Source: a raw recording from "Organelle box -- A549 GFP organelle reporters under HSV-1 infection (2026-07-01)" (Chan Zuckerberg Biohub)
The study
Live A549 human lung adenocarcinoma cells, each well carrying one GFP-tagged organelle marker, were left uninfected or infected with mCherry-tagged herpes simplex virus 1 (HSV-1) at MOI 3 and imaged by spinning-disk confocal every 3 h. The collection pairs organelle, label-free, nuclear and virus channels.

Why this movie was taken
It is one of 9 uninfected control fields (well A6) for the CLTA marker, to compare with 16 infected fields (well B6). Top left: GFP-CLTA, a marker for clathrin-coated vesicles (maximum projection, perhaps not the cells' whole depth). Top right: label-free phase, one plane. Bottom left: the virus's mCherry channel, one plane; no virus was added to this well. Bottom right: Hoechst (DNA), one plane. There are 7 frames, at 0, 3, 6, 9, 12, 15 and 18 h after virus was added to the infected wells; 0.351 µm per pixel. Fluorescence is shown at fixed contrast with gamma 0.7, and the brightest parts can saturate. Bleaching, drift and focus are uncorrected. Cells can move, divide or detach unseen between frames, and fields of one well may overlap. The field was not chosen for what it shows and may be uneventful.

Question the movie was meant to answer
Without virus, what do the CLTA signal, cells and nuclei look like over 18 h, and does anything change?

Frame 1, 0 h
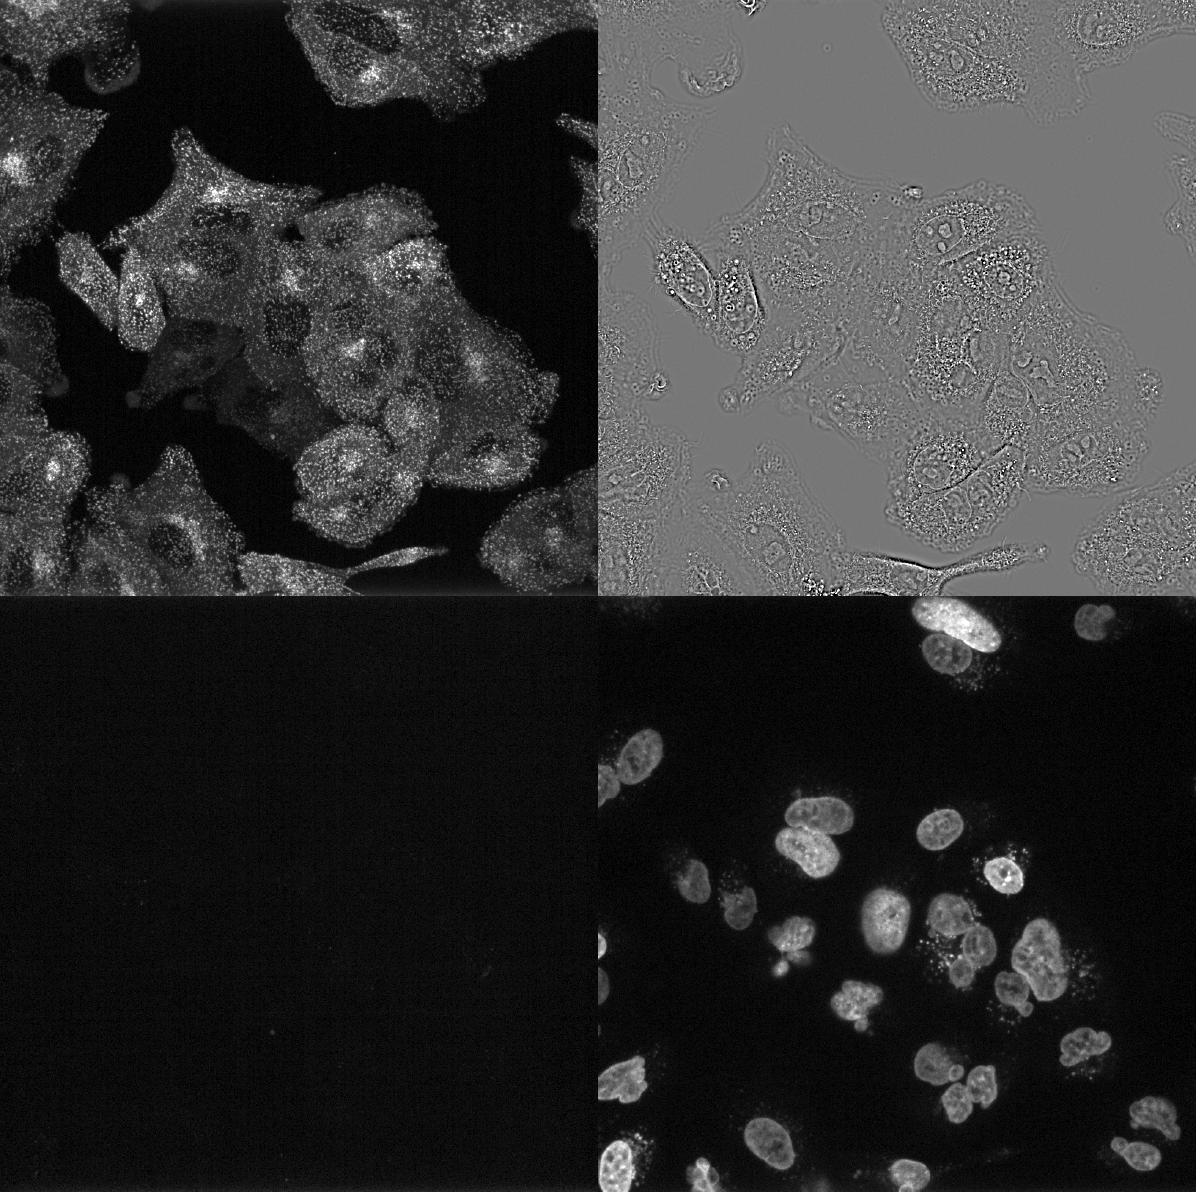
These A549 lung carcinoma cells are running ordinary clathrin traffic. Clathrin light chain A joins heavy chains in the lattices that bend membrane into coated pits and vesicles; these carry receptors in from the plasma membrane and sort cargo at the trans-Golgi network (TGN) and endosomes. Both pools seem present: GFP-CLTA puncta dot most cells out to their margins, and a brighter patch sits beside many nuclei, probably TGN and recycling endosomes. A maximum projection cannot separate surface pits from internal vesicles, and three-hour sampling cannot follow single coats, which in other cells last about a minute. A few cells in the central island are much dimmer, probably because tagged CLTA expression varies.

The cells are mostly flat and spread in epithelial islands with open space around them; two at the island's edge are compact and refractile. Many nuclei are already lobed or have small satellite bodies resembling micronuclei, so without virus these shapes reflect the line's unstable genome, or possibly stress from dye or imaging. Hoechst specks beside some nuclei may be dye trapped in lysosomes, or mitochondrial DNA. The mCherry channel is essentially empty, as expected. This control will show how much clathrin distribution, nuclear shape and cell number shift without HSV-1.

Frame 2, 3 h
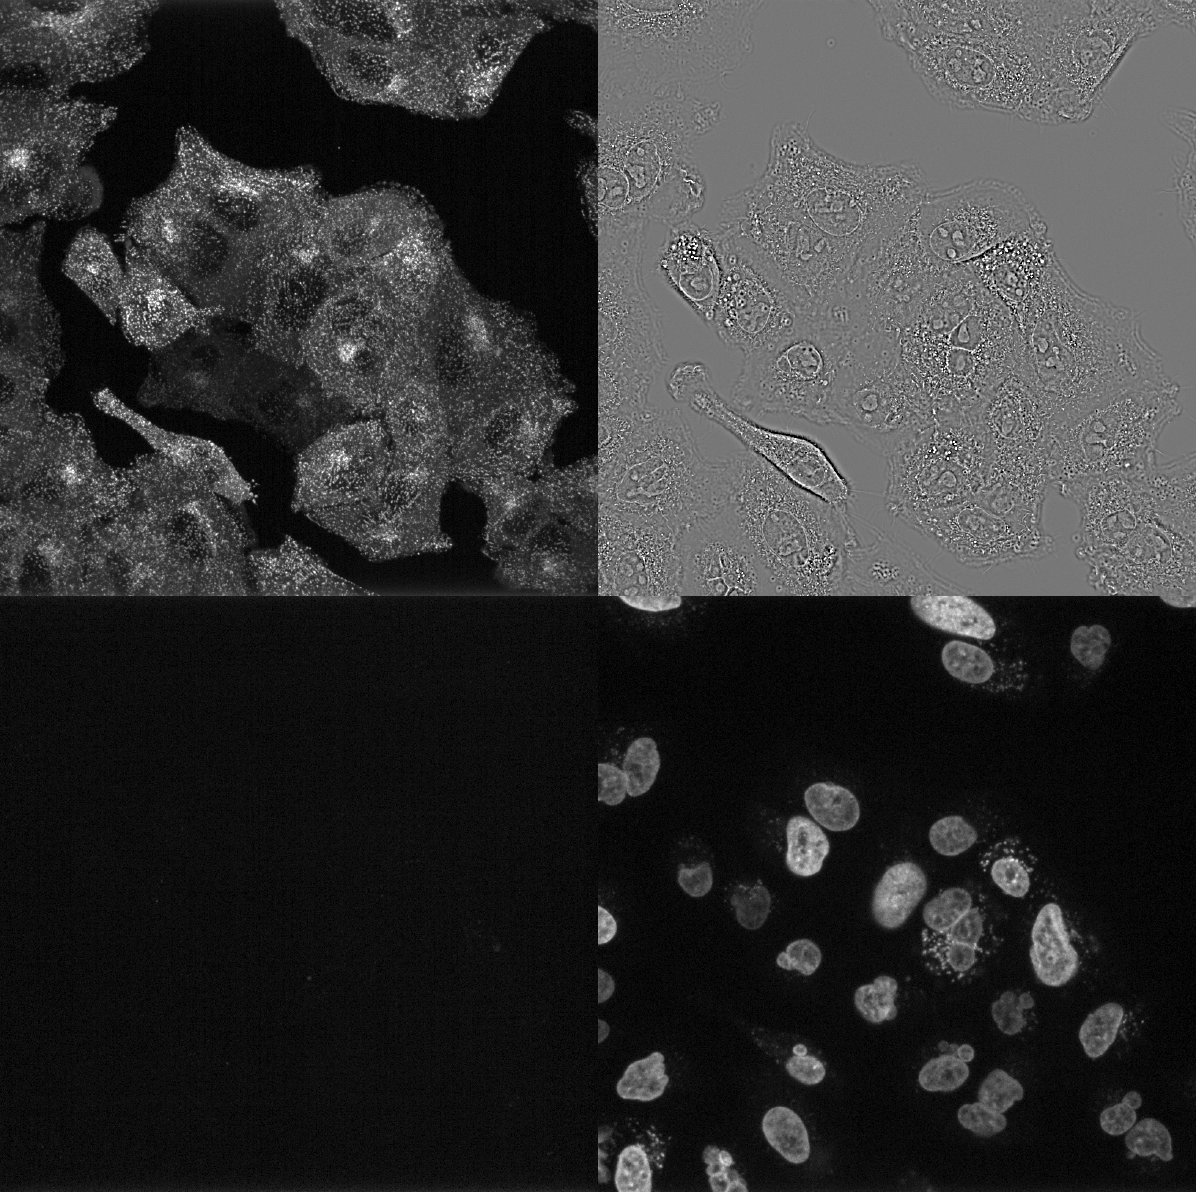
The uninfected cells keep spreading and crawling while their clathrin organisation holds. GFP-CLTA still marks scattered puncta and patches beside nuclei, so both pools persist, though individual coats have probably turned over many times. The weakly labelled cells remain dim, favouring stable expression differences.

One of the two compact cells beside the island has flattened, so at least for that cell the refractile shape was not a sign of dying. Cells at the island's far margin now meet the neighbouring group, probably through actin-driven protrusion. A spindle-shaped cell with a long tail now occupies the gap; it may be the tailed cell from the lower edge, migrated and turned, but three hours is too long to be sure.

Several nuclei shifted or changed outline, and one large lobed nucleus looks narrower and smoother, so some lobing probably reflects mechanical load or the single focal plane rather than only genome instability. Hoechst specks are more conspicuous around a few nuclei in granule-rich cells, fitting lysosomal dye without proving it. No mitotic figures or mCherry rise appear.

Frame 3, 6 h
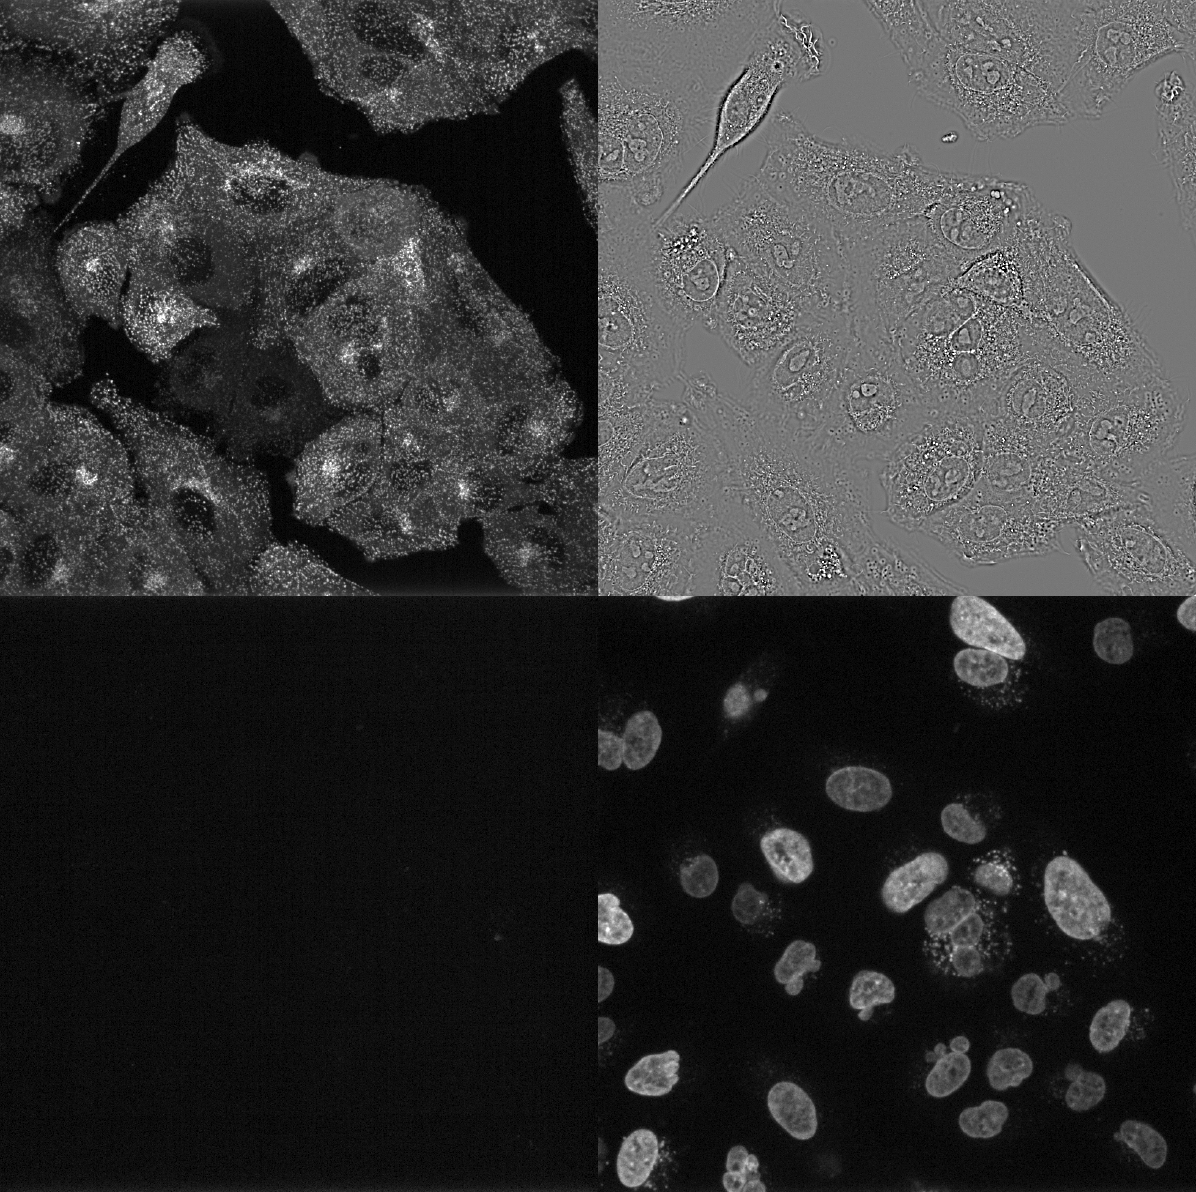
Migration dominates this interval, while clathrin organisation mostly holds. The spindle cell has left the gap near the weakly labelled cells, and a similar one now lies beyond the island's opposite end. Both have a nucleus of similar size with one small satellite, so this is probably the same cell, having crawled at least 130 µm, or about 43 µm per hour. Its broad front and thin tail suggest actin-driven protrusion ahead and slow release behind. A cell from the lower group now extends into the vacated gap.

The second compact cell has also flattened, with a perinuclear CLTA patch now prominent, so neither compact cell was dying. A granule-rich cell beside the multinucleate-looking cluster has instead contracted into a small refractile body with concentrated CLTA puncta, perhaps squeezed by its spreading neighbours.

CLTA puncta and perinuclear patches persist in most cells, and the dim cells stay dim. One cell at the island's upper edge is an exception: its CLTA has become diffuse, with weaker puncta than anywhere else in the sheet, although its overall signal is not low.

Several touching nuclei have separated as cells rearranged, and the large, narrowed nucleus has broadened again, supporting reversible mechanical deformation or focus. Satellites persist beside several nuclei, consistent with micronuclei or blebs that are stable over hours. No mitosis is visible, and mCherry remains at background.

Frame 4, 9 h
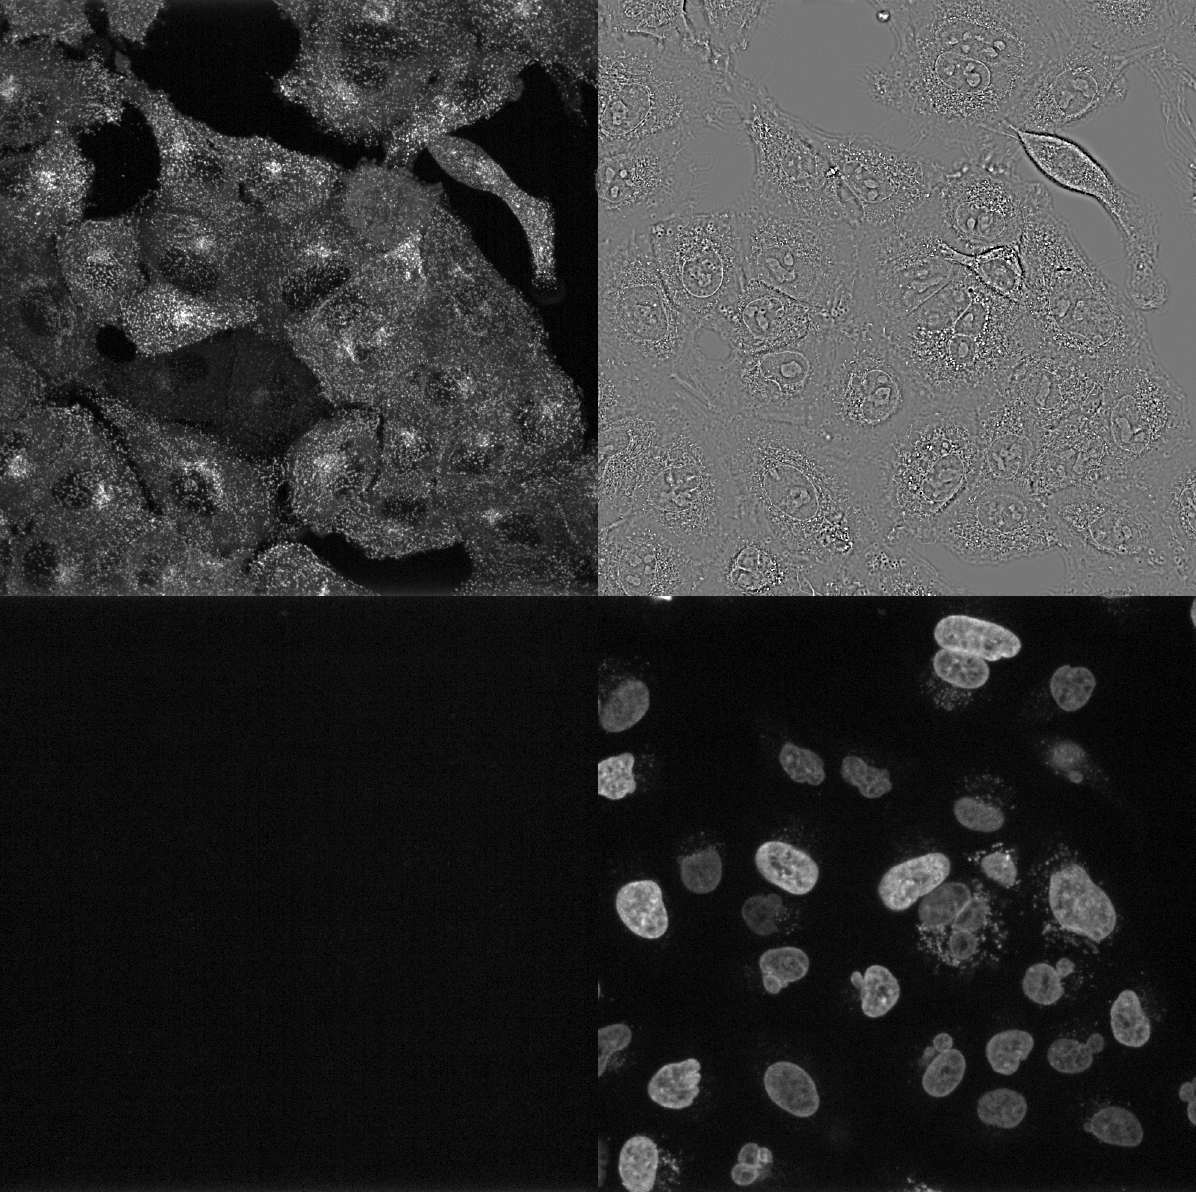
One cell at the island's upper edge has probably divided, the first proliferation seen in this control. Its large oval nucleus at 6 h is replaced by two smaller nuclei side by side in two adjoining cells, each carrying close to half of the earlier Hoechst signal, as expected of sisters. Mitosis in cultured human cells takes roughly an hour, so it could fall between frames. Each presumed daughter has its own perinuclear CLTA patch, consistent with the TGN and endosomes, normally dispersed in mitosis, having reassembled. Their slightly lobed outlines may reflect recent nuclear re-formation.

The spindle cell, recognised by its nuclear satellite, has probably crawled about 115 µm along the gap above the island, broad end leading. Elsewhere, sheets are closing gaps: the weakly labelled cells have spread, leaving a small hole, and one daughter reaches the neighbouring group.

Specks are more evident around the large edge nucleus and the multinucleate-looking cluster, fitting gradual lysosomal dye uptake or a focus change. CLTA puncta persist in most cells, the upper-edge cell remains diffuse, and mCherry stays at background.

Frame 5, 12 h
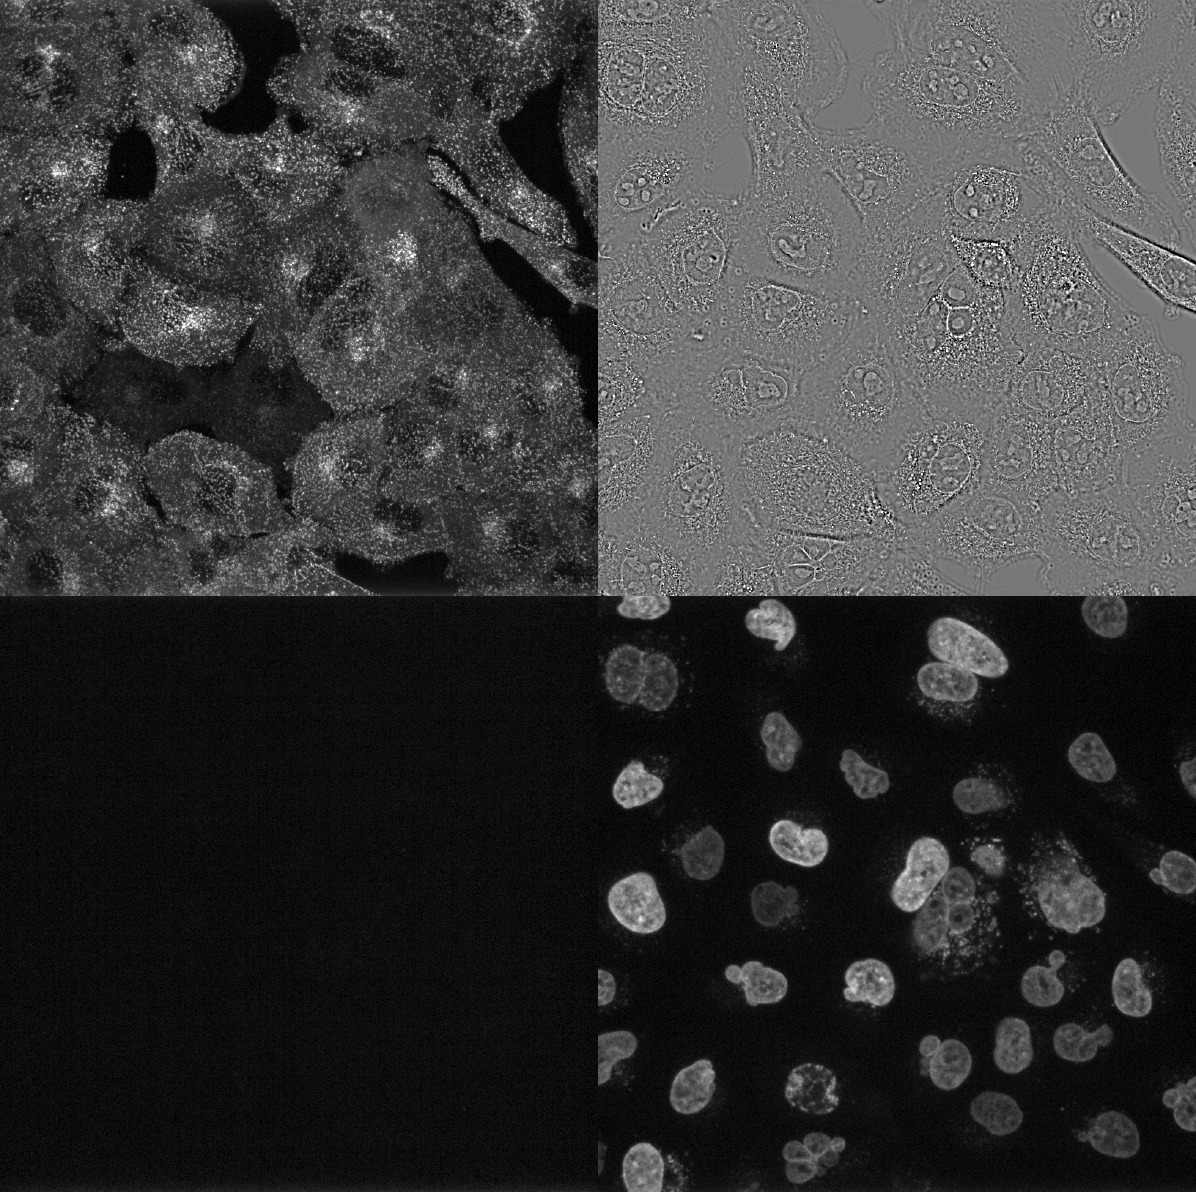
One cell below the weakly labelled pair appears to be entering mitosis, the first direct sign of it here. Its smooth oval nucleus has become a rounded mass of bright chromatin clumps around darker spaces, and its nucleoli are no longer evident in phase, fitting late prophase or prometaphase. The cell has drawn in from its neighbours without fully rounding. Its perinuclear CLTA patch has weakened by about a third relative to the rest of the cell, leaving a thinner crescent, consistent with TGN and endosome dispersal that is under way but incomplete. Apoptotic condensation is less likely without visible blebbing or fragmentation.

The two presumed daughters have moved apart but remain lobed, weakening recent nuclear re-formation as the explanation.

Cells are still closing gaps: the hole beside the dim cells has sealed, and a cell has entered the upper space from outside the field. The spindle cell has probably crawled another 55 µm, while its neighbour elongated along the vacated gap. A cell with two large apposed nuclei sharing one CLTA patch now lies fully in view at the left edge. It is probably the cell there whose touching nuclei were partly cut off by the field margin from 0 to 6 h, so its binucleate state is not new. Elsewhere, CLTA organisation holds; mCherry stays at background.

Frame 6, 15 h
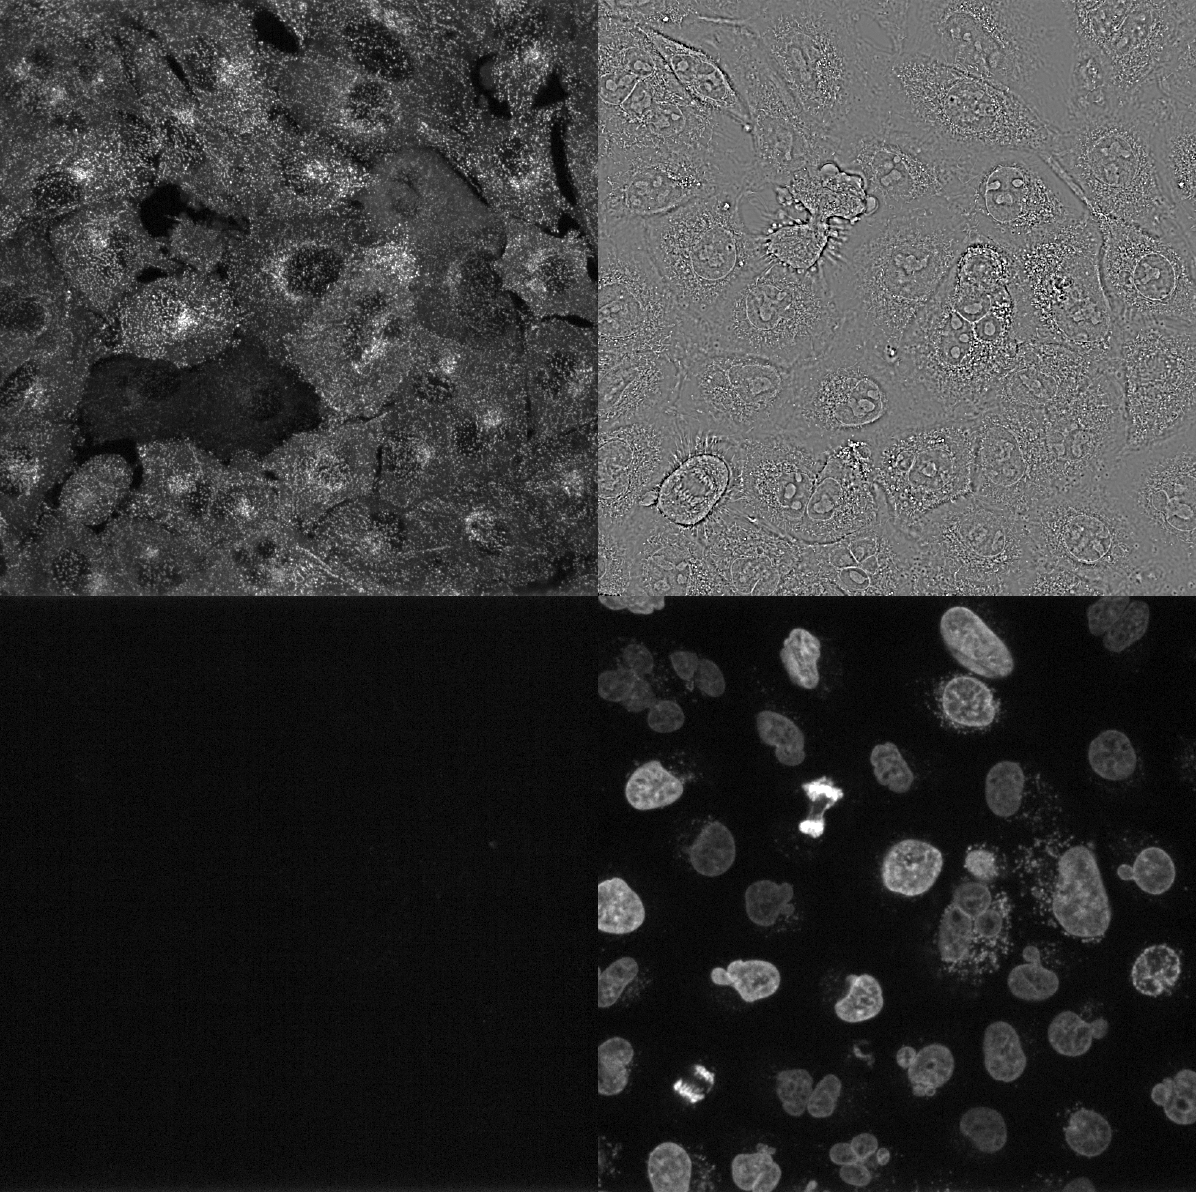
Proliferation now dominates. The cell entering mitosis at 12 h has probably finished dividing: two smaller nuclei lie side by side in its place, with a CLTA patch beside each, so TGN and endosomes have apparently regathered. A faint Hoechst fragment nearby lies on a granular body that has been at this cell's margin since before the division, so debris is likelier than missegregated chromatin.

Two neighbours that were in interphase at 12 h are separating their chromosomes. The lower one, in anaphase, has two parallel chromatin plates inside a compact body tethered by retraction fibres; its CLTA is dispersed puncta. The other, near the upper-left gap, is cleaving and blebbing, but chromatin still stretches between its two masses. Such bridges often come from fused or still-entangled chromosomes and can seed micronuclei, supporting genome instability here, though Hoechst and light stress could contribute.

At the left edge, where one cell held two large nuclei at 12 h, there are now about six small, dim ones, two of them in a spindle-shaped cell. Together they hold slightly less Hoechst signal than the original pair, so an abnormal division of the binucleate cell, unseen between frames, is plausible; arrival of other cells cannot be excluded. Clumped chromatin in a right-edge nucleus, and more weakly in an upper one, suggests prophase.

The spindle cell, recognised by its satellite nucleus, has spread and joined the sheet, so gaps have narrowed. mCherry stays at background.

